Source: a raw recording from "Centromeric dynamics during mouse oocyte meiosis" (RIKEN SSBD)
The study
The collection holds confocal time-lapses of mouse oocytes in meiosis, on SUMO, PIAS ligases, Sgo2 and PP2A at centromeres, and on centromeric cohesion.

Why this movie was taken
It is one of several recordings of oocytes expressing mEGFP-tagged PIAS1, PIAS2 or PIAS3, apparently made to follow where each ligase is. No drug or other treatment is stated. Left: fluorescence, a maximum projection of 17 planes 1.5 µm apart, so depth is lost and overlap of colours need not mean contact. Green is mEGFP-PIAS1; magenta is not named and is probably H2B-mCherry (chromosomes). Right: transmitted light, middle plane only. 0.128 µm per pixel, field 33 µm. 218 frames, about 2.99 min apart, 0 to 649.8 min; the meiotic stage at the start is not recorded. 129 frames are missing and black, so events may fall in gaps. Jumps of the whole field are probably microscope re-centring. Images are smoothed, gamma 0.8, with fixed contrast per channel; bleaching is uncorrected, so dimming may not be biological.
Question the movie was meant to answer (inferred): where is PIAS1 in the oocyte relative to the chromosomes, and does this change over time?

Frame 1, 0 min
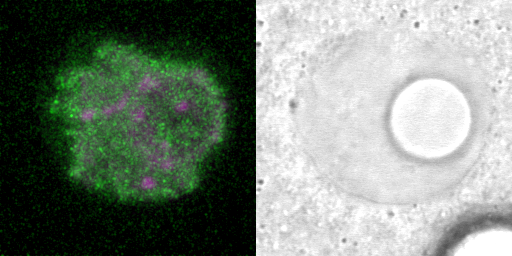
This is a mouse oocyte held in meiotic prophase I, seen around its nucleus, the germinal vesicle. The nuclear envelope still separates smooth nucleoplasm, about 25 µm across, from granular cytoplasm. The refractile sphere inside, about 10 µm wide, is most likely the nucleolus; the one at the edge of the view lies outside the nucleus and may be an oil droplet left by injection.

PIAS1 is a SUMO E3 ligase: it helps the conjugating enzyme Ubc9 attach SUMO to target proteins, many of them nuclear or chromosomal. When such oocytes resume meiosis, the envelope breaks down, bivalents condense and a spindle forms. The movie can show whether PIAS1 then joins the chromosomes or disperses.

For now, mEGFP-PIAS1 is concentrated in the nucleus, with little signal in the cytoplasm, as expected if it is imported and retained. It is finely grainy through the nucleoplasm, though noise adds to this, and somewhat weaker over part of the nucleolus. The chromatin, probably marked by H2B-mCherry, forms scattered patches and strands, not yet separate bivalents. PIAS1 is not visibly enriched on the brightest patches. The lobed fluorescent outline could reflect a folding envelope, but the smoother transmitted-light boundary argues that breakdown has not happened.

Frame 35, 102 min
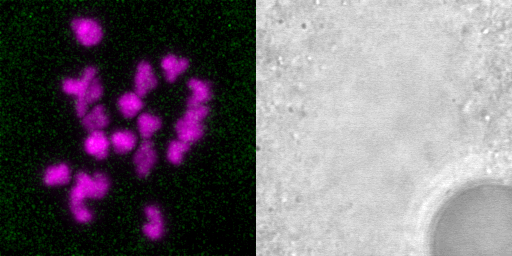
The oocyte has resumed meiosis: its nuclear envelope has broken down and its chromatin has condensed into separate bivalents, while PIAS1 has lost its nuclear pool. The envelope is still sharp at 24 min and gone by 33 min, when only a sphere of about 3 µm remains, perhaps a nucleolar remnant, and the chromatin is a tangled mass around an empty pocket. Rising Cdk1 activity normally drives all three changes.

mEGFP-PIAS1 leaves in two steps. By 24–27 min it has drained from chromatin-free nucleoplasm, yet it still outlines the condensing chromatin threads and the chromatin around the nucleolus, so part of the nuclear pool is evidently held on or close to chromatin. At 33 min that chromatin fraction is about a third of its starting brightness but still roughly three times the surroundings; by 54 min it is close to background. Dilution could explain the loss of free protein, since a typical oocyte holds roughly 30 times the nuclear volume; the chromatin fraction must also be released or destroyed, and bleaching may add. No clear chromosomal or centromeric enrichment remains by 102 min.

Bivalents are distinct by 69 min, then spread from about 25 to 30 µm across by 102 min, within granule-poor cytoplasm. Microtubules, unlabelled here, probably push them outward as the spindle begins to assemble; they are not yet aligned.

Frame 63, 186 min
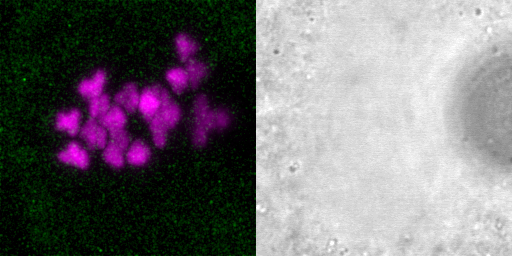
The oocyte is in prometaphase I, drawing its scattered bivalents together, probably as microtubules organise into a spindle. The outermost bivalents stay far out through 144 min, then most have gathered by 171 min. The set's longest extent falls from about 29 to 23 µm by 186 min, and its extent across that direction is clearly reduced. Rotation of the set in depth could account for part of this. No single metaphase plate has formed, and several bivalents still lie apart.

From 129 to 171 min several bivalents become rods up to about 6–7 µm long, lying roughly parallel. This suggests opposing kinetochore pulls on homologs still linked by chiasmata and arm cohesin. Most look shorter by 186 min, so that tension was perhaps transient, or the rods tilted. The dim bivalents beside the presumed oil droplet are probably shaded by it.

PIAS1 shows no distinct centromeric foci or chromosomal enrichment, only weak signal brightest in the surrounding cytoplasm, so any bound fraction is below detection.

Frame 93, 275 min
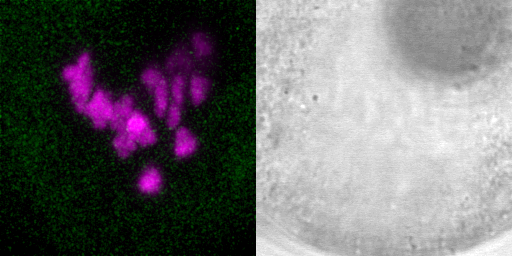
The oocyte is still in prometaphase I, and its bivalents are being pulled without yet settling on one plate. Rods reappear by 216 min, and at 275 min several up to about 6 µm long lie roughly parallel, some with two lobes. This suggests homologs stretched along a shared spindle axis, so their shortness at 186 min was more likely tilt or a brief lapse in tension.

Between 261 and 275 min, bivalents on one side close up into an oblique band, perhaps the start of alignment or merely overlap in projection. The set still spans about 21 µm, and one outlying bivalent remains separate at 261 and 275 min. Such slow progress is usual in mouse oocytes, where stable kinetochore attachments form over hours.

The oocyte edge is now in view, but movement toward the cortex cannot be told from rotation or re-centring.

PIAS1 still marks no chromosomes or centromeres consistently. Its faint signal drops outside the oocyte, consistent with a dispersed cytoplasmic pool, although autofluorescence may contribute.

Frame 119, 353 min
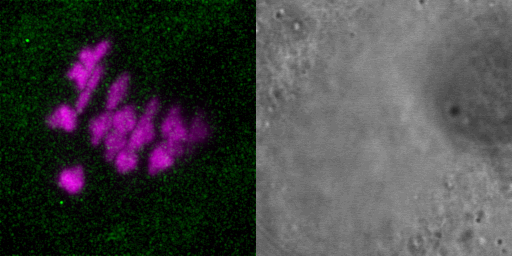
The oocyte is gaining spindle bipolarity in late prometaphase I, though its bivalents still have no tight metaphase plate. By 302 min rods lean in a common direction, and by 353 min most bivalents form a loose band with rods up to about 6–7 µm long lying roughly across it. This is the geometry expected when homologs are pulled toward opposite poles while chiasmata and arm cohesin hold them together; none has visibly separated.

Alignment is incomplete: one compact bivalent lies well off the band at 353 min, probably toward one pole, and could be poorly attached, although a compact shape may also be a rod seen end-on. Such a bivalent could help keep the spindle checkpoint active. The rods and presumed droplet turn the same way by similar amounts, so the oocyte probably rolled rather than the spindle alone.

PIAS1 still gathers at no repeatable centromeric site; isolated bright specks last only single frames. Its weak grain over the bivalents does not clearly exceed that in cytoplasm.

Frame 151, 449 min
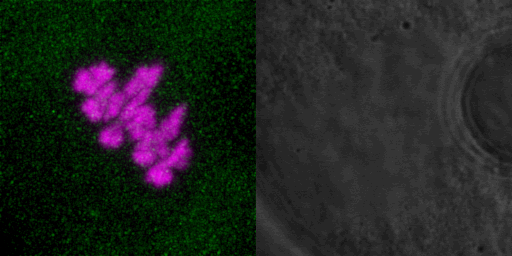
The oocyte is completing most of its congression, moving from late prometaphase I toward metaphase I. The outlying bivalent from 353 min is no longer isolated by 386 min, and the set's extent across the band falls from roughly 20 to 14 µm by then, then more slowly to about 12 µm. Attachment correction and plate-directed motors probably drive this, although rotation can contribute. Rods keep a common slant across the band, as expected for homologs under bipolar tension. A chain about 11 µm long at 386–401 min could be one overstretched bivalent or two overlapping; it later shortens, with no sign of anaphase. The plate is still loose and staggered, so the checkpoint may remain active.

PIAS1 still shows no centromeric pattern. Its diffuse cytoplasmic signal rises modestly, perhaps through continued translation or less shading, and stays weaker around the chromosomes. A faint recurring cytoplasmic patch could be an aggregate or autofluorescent. The bivalents once beside the presumed droplet brighten as it moves away, supporting shading.

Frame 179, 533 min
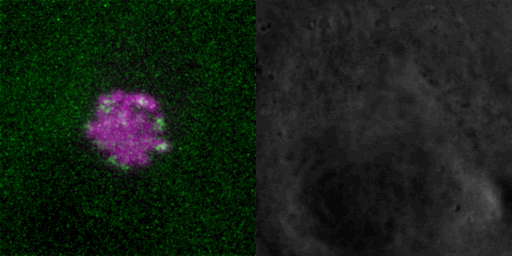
The oocyte goes through anaphase I, and PIAS1 begins loading onto its chromosomes shortly before. At 461–476 min the bivalents are still joined in a loose metaphase I band about 18 µm long, yet faint mEGFP-PIAS1 patches now recur on them, where none stood out at 449 min. By 497 min the homologs have separated into two chromosome sets of similar size, about 17 µm apart centre to centre, some arms trailing back toward the partner set. Segregation therefore began between 476 and 497 min, about 7.5 h after nuclear envelope breakdown.

PIAS1 is brighter on the set that stays in view. At 497 min its patches there sit about 1 µm toward the pole, on average, from the centre of the chromatin. Mouse centromeres lie near chromosome ends [PMC8486315] and normally lead in anaphase, so this fits pericentromeric binding, though no centromere marker confirms it.

By 509 min this set has packed into a rounded cluster about 11 µm across, as in telophase I; its partner is out of view, and a completed polar body cannot be made out. PIAS1 patches about 1–2 µm wide persist from 509 to 533 min, mostly around the rim, so they are not noise. Cdk1-bound cyclin B1 is destroyed during metaphase in mouse oocytes [PMC6416240], so falling Cdk1 could permit binding, but that is a guess. Diffuse cytoplasmic PIAS1 remains, so only part of the pool is recruited. Chromatin dims by 533 min, perhaps through bleaching, depth or shading.

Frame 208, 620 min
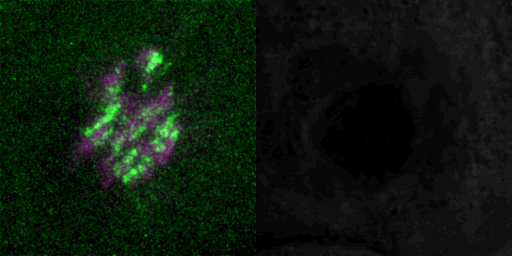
The oocyte has entered meiosis II directly: the compact telophase set loosens into prometaphase II, and PIAS1 loads onto its chromosomes far more heavily. The cluster is still about 12 µm wide at 548 min, swells to about 14 µm by 560 min, and by 581 min is drawn out into a ragged band about 21 µm long. From 608 to 620 min it is a set of largely parallel rods, with one outlier. A reassembling spindle, unlabelled here, probably pulls the chromosomes apart again.

At 581 min a second chromatin mass enters the edge of view, at least 12 µm from the set. It is probably the partner from anaphase I, perhaps in the polar body. PIAS1 is near background there, although only its margin is seen, while the followed set is bright.

PIAS1 on the chromosomes rises from patches at 533–548 min to bright, larger patches by 581 min, and streaks up to about 6 µm long at 620 min, a rise bleaching cannot explain. Most of the increase relative to the surroundings is complete by 581 min. The streaks run along or beside the chromatin, so pericentromeric patches cannot be the whole story; chromosome axes or sister interfaces are possible. Cdk1 is normally high again in prometaphase II, so low Cdk1 cannot be the only condition for binding. Dimmer chromatin may reflect bleaching, depth or shading by the presumed droplet, which now lies in line with the set.

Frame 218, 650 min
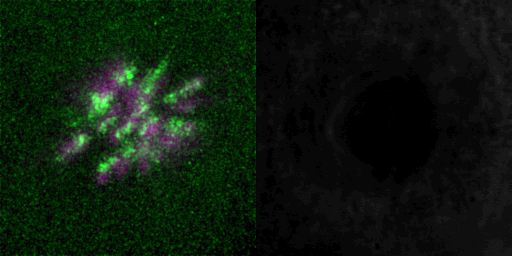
The oocyte is still in prometaphase II, pulling its chromosomes without aligning them, and PIAS1 stays bound: the heavy loading seen at 620 min is sustained, not transient. The rods keep a broadly common lean, but the set's overall length swings between about 17 and 24 µm and no plate forms. One chromosome lies several micrometres outside the set at 641–647 min, carrying its own PIAS1; by 650 min a rod about 5 µm long sits close to the set on that side, perhaps the same chromosome drawn back or its neighbour. Such excursions suggest unstable kinetochore attachments, although rotation could contribute.

mEGFP-PIAS1 forms grainy streaks and brighter clumps on most rods. Nearly all of this signal overlaps chromatin in projection, with a few streak ends reaching beyond detectable chromatin. This fits an axial or chromosome-surface pool better than centromeres alone, but fast movement between channels could offset the signals.

Neither the partner set nor a polar body is in view, and sister chromatids have not visibly separated. Overall, PIAS1 goes from nuclear, with a chromatin-held fraction, to dispersed, then back to the chromosomes from late metaphase I through meiosis II, by a mechanism this movie cannot identify.

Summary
This mouse oocyte completes chromosome segregation in meiosis I and enters meiosis II, while PIAS1, a SUMO ligase, passes through three states. At 0 min, mEGFP-PIAS1 is concentrated in the germinal vesicle. As the envelope breaks down, by 33 min, free PIAS1 drains away first; a chromatin-held fraction lasts longer and is close to background by 54 min.

The chromatin condenses into distinct bivalents by 69 min, which spread to about 30 µm by 102 min and then gather. Rods seen intermittently from 129 min, and leaning in a common direction by 302–353 min, suggest that an unlabelled spindle is pulling homologs still held together by chiasmata and cohesin. Congression advances by 386–449 min without a tight plate.

Faint PIAS1 patches appear on the still-joined bivalents at 461–476 min. By 497 min homologs have separated into two sets about 17 µm apart: anaphase I. The set followed packs into a cluster about 11 µm wide by 509 min, then reopens from about 560 min into rods heavily loaded with PIAS1, as expected for prometaphase II. It has not aligned by 650 min. A completed polar body is never clearly seen, but a second chromatin mass with little PIAS1 appears at 581 min.

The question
The movie largely answers it. PIAS1's location clearly changes: nuclear at 0 min; on condensing chromatin threads at 24–33 min; dispersed, with no detectable chromosomal enrichment, from about 102 to 449 min; in faint patches on metaphase I bivalents at 461–476 min; in bright patches, poleward in the better-labelled set, at anaphase I (497 min), and mostly around the telophase cluster's rim at 509–533 min; and along or beside most rods at 581–650 min. The late rise cannot come from bleaching.

Three other oocytes expressing the same protein also lose nuclear PIAS1 early and load it onto chromosomes around anaphase I. The lead varies: one shows patches more than an hour before separation, two only around separation itself.

Two points stay open. A small bound fraction could have been missed in prometaphase. Projection, without a centromere marker, cannot separate pericentromeric, axial and surface binding. This is also overexpressed, tagged protein.

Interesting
1. PIAS1 returns to chromosomes late in metaphase I, before homologs visibly separate, and stays through meiosis II. Declining Cdk1 could start it, since Cdk1-bound cyclin B1 is destroyed in metaphase I [PMC6416240], but persistence into prometaphase II, when Cdk1 is normally high again, suggests another control, such as a newly exposed binding site. Imaging PIAS1 with cyclin B1 or securin, and adding a Cdk1 or proteasome inhibitor before 449 min, would test this.

2. Binding changes from poleward patches in the better-labelled set at anaphase I, which fit pericentromeres, to streaks up to about 6 µm in meiosis II. These could mark chromosome axes, surfaces or stretched chromatin; I have low confidence in any one. Fast, unprojected imaging with REC8, topoisomerase II and a centromere marker, plus PIAS1 lacking its DNA-binding SAP domain, could distinguish them.

3. The two chromosome sets load PIAS1 unequally: the set followed is brighter at 497 min, and the mass at 581 min has almost none. Two of the other oocytes end with PIAS1 strong on the oocyte's set and near absent in the polar body. Limited supply or a different cell-cycle state in the polar body could explain it, though depth and the edge of view weaken the comparison here. Whole-oocyte imaging of both sets would test it; controls lacking mEGFP-PIAS1 would show whether expression disturbs division.

